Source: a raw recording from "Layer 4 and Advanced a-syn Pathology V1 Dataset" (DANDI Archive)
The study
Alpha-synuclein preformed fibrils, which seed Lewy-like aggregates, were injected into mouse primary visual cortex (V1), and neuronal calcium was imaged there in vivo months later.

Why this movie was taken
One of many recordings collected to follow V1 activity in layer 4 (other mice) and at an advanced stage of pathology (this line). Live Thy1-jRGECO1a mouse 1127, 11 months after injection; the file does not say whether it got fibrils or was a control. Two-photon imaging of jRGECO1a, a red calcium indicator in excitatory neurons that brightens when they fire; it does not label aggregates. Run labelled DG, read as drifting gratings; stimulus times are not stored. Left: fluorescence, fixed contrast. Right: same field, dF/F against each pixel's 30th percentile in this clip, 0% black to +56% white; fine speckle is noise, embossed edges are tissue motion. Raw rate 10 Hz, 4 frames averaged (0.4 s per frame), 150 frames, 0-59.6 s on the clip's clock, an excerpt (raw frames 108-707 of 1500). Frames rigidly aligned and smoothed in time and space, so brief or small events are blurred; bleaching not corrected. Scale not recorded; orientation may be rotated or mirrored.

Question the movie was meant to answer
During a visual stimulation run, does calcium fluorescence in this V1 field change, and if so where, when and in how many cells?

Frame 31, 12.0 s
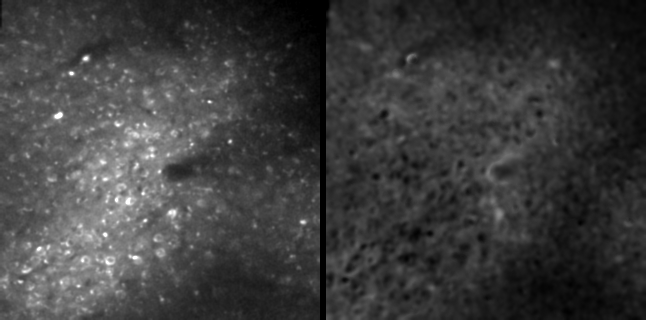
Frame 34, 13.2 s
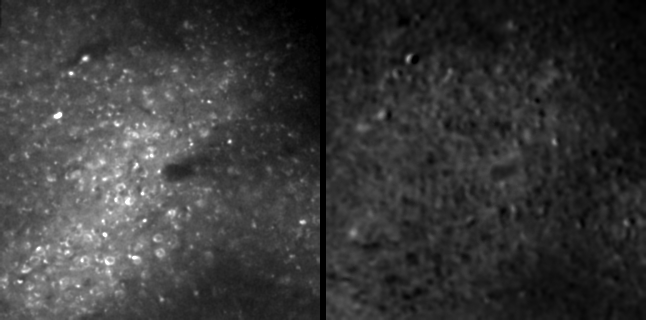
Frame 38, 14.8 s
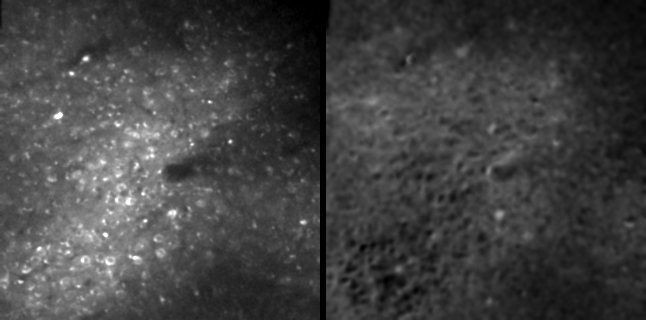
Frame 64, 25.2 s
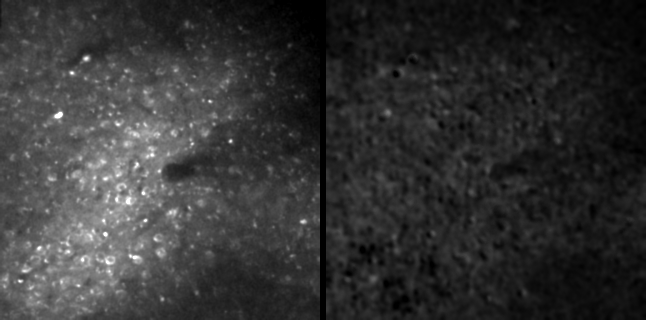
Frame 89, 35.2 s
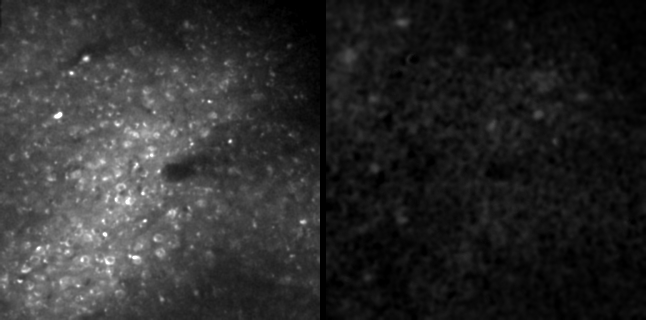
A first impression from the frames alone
The same scattered group of sites appears to reactivate about every 12 s, or three of the ~4 s network cycles. Seen: in the close-ups, two sites left of the vessel lie at matching positions at 23.6 and 35.2 s. The lower one is also visible at 11.6 and 42.4-43.2 s. The site up and right of the vessel is active at both 23.6 and 35.2-35.6 s. The site beyond the overfilled cell is visible at 11.6, 35.2-35.6 and 47.6 s, and also at 14.8-15.2 s. The main recurrences are about 12 s apart, and the lower site's extra event follows by about 8 s. My notes treated these as separate bursts. Inference: the sites could be one co-tuned ensemble driven whenever a preferred grating returns, or a spontaneously replayed ensemble. Membership varies between events, the signals are weak, and I matched positions by eye, so chance recurrence among many sites is a real alternative.

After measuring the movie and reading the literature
V1 cells flash on a four-second beat
In one recording of mouse visual cortex, four cell-sized spots brighten repeatedly at the same point of a four-second rhythm that is probably the stimulus cycle, and their apparent 12-second group repeat is most likely just three steps of that rhythm with changing membership.

The decisive tests, aligning to the stimulus log and using all 1500 raw frames, could not be run, so the cause below is inferred.

The first reader saw weak soma-sized flashes recur in a scattered group and suggested a 12 s return. The flashes are real at 4 of 4 sites: rises of roughly 6-14% after motion and neuropil correction, with 59 upward against 1 downward site in the field. Several are weak: without neuropil removal only 10 of the peaks reach threshold.

What organises them is a 4 s clock. All 18 of 18 peaks after 8 s lie in three adjacent frames of the ten-frame cycle. The sites were chosen by eye, so the nominal significance is generous, but 10 of 10 uncorrected and 15 of 15 differently corrected peaks fall there too, while quiet sites are at chance. Other active sites in this movie lock less strongly (R=0.26), and sites in the other grating movies hardly at all (R=0.07-0.23). The field's best period is near 4 s in all five grating-labelled movies from three mice, but exceeds a noise model in only three of five; the one spontaneous movie lacks it. The stimulus cycle is the best reading. Under such a clock, 12 s gaps are common by arithmetic.

Is there a group returning on every third cycle? Three or more sites fire at 11.2, 23.6 and 35.2 s, but at 47.6 s only one fires strongly and at 59 s none: 3 of 5 expected steps. Sites also fire at 15.2, 31.2 and 42.8 s. Shuffling cycles leaves a marginal 12 s excess, corrected p=0.03-0.12 by threshold, and 32 s does better at two of four thresholds. Over all sites the 23.6 and 35.2 s cycles overlap at chance, and 0 of 4 other movies show a 12 s excess. The whole-population test failed its positive control; the four-site test passed for a reliable group but would miss a sloppy one. A one-minute excerpt holds only about five 12 s periods.

Motion is unlikely for the main recurrences, but the bright overfilled cell jumps at 12.8 and 14.4 s, so events near 15 s are less secure. Averaging and compression do not readily explain the rhythm.

Ordinary, unreliable visual responses, perhaps with a few co-tuned cells, are the best explanation. Whether this mouse received fibrils is unknown, so nothing follows about pathology. Grating responses in this mouse line and V1 ensembles are in print; no paper on this dataset was found.

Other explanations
1) Co-tuned cells driven by the same returning grating. For: A, B and D fire together at both 23.6 and 35.2 s; joint firing is marginal (p=0.03-0.18). Against: overlap of all active sites is at chance (6 against 4.6, p=0.28); absent at 47.6 and 59 s. About 25%. It would be ordinary tuning; needs the order log.

2) Spontaneously replayed ensemble. Against: 18 of 18 peaks locked to a clock whose period recurs in the grating-labelled movies and not in the spontaneous one. About 3%.

3) Motion or focus. Against: residual shifts at most 0.55 px; 59 upward to 1 downward site; no matching peak at the overfilled cell's edge at 23.6 (1.9 SD), 35.2 (-0.9) or 47.6 s (0.3). For: that edge does jump at 12.8 (4.0 SD) and 14.4 s (6.9 SD), next to the embossed frames, so the 15.2 s events of B and C are less secure. The overfilled cell is also display-saturated, hence an imperfect control. About 3% for the main recurrences.

4) Processing: 4-frame averaging, 1-2-1 smoothing, video compression. One 4 s cycle is exactly 10 movie frames, so this was checked: frame-difference and block-edge measures show no consistent 10-frame rhythm; fine detail in the main movie has a modest one (0.31), and frame difference 0.33 in two other grating movies, against 0.05-0.07 in the spontaneous movie, as expected if brightness itself varies. About 1%.

5) Shared gain or arousal. Across cycles, pairs of sites are slightly more correlated than shuffled (0.025 against 0.000±0.008). A plausible contributor.

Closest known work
Nearest: PMC6181368 (passages opened). Thy1-jRGECO1a mice, two-photon V1, gratings in 8 directions, single trials plotted with averages. Same line type, area and kind of response; differs in having no fibrils, light anesthesia and known stimulus times. Nothing established here goes beyond it except the recording itself.

PMC8376248 (passages opened): V1 ensembles in awake mice, spontaneous and evoked by 50 repeats of one grating, tested against shuffles, with partly changing membership. Same kind of claim as the proposed ensemble; no 12 s recurrence in the passages read.

PMC4338011 (passages opened): V1 population activity, 8-direction gratings of about 3 s repeated 8 times, plus grey screen. Relevant to tuned, imperfectly reliable responses.

PMC8643497 (passages opened): striatal fibril seeding, somatosensory cortex, raised activity and whisking-related correlations. Related disease model, no visual stimulus.

PMC5955581 (not opened; abstract opening): tuned and untuned V1 cells co-vary on single trials.

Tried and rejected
Lag similarity over 58 sites: 4 s ripples, nothing above block-shuffled nulls at 12 s.

Best-four-sites lag test over 59 sites: 12 s p=0.021 uncorrected, 0.087 corrected. Its positive control failed, finding an implanted 12 s group of four in 7.5-12.5% of runs, so its negative counts for little. The named-site test does work: 100% detection of a perfectly reliable implant, 82% at 80% reliability, 28% with many other events. A sloppy 12 s group cannot be excluded.

Onset and offset phases: histograms hinted at two phases, but the half-cycle measure was inconsistent; dropped.

The 11.2 and 15.2 s overlap (14 sites, p=0.002) lies in the fast early decline and motion embossing; not interpreted.

Other lags: 4 s pairs exceed shuffle in 16238568, 16238450 and also the spontaneous movie (p=0.003-0.012), which also shows 16 s (p=0.013); so short-lag excess is not specific to gratings.

The field test against a noise model weakened the replication (3 of 5 grating movies).

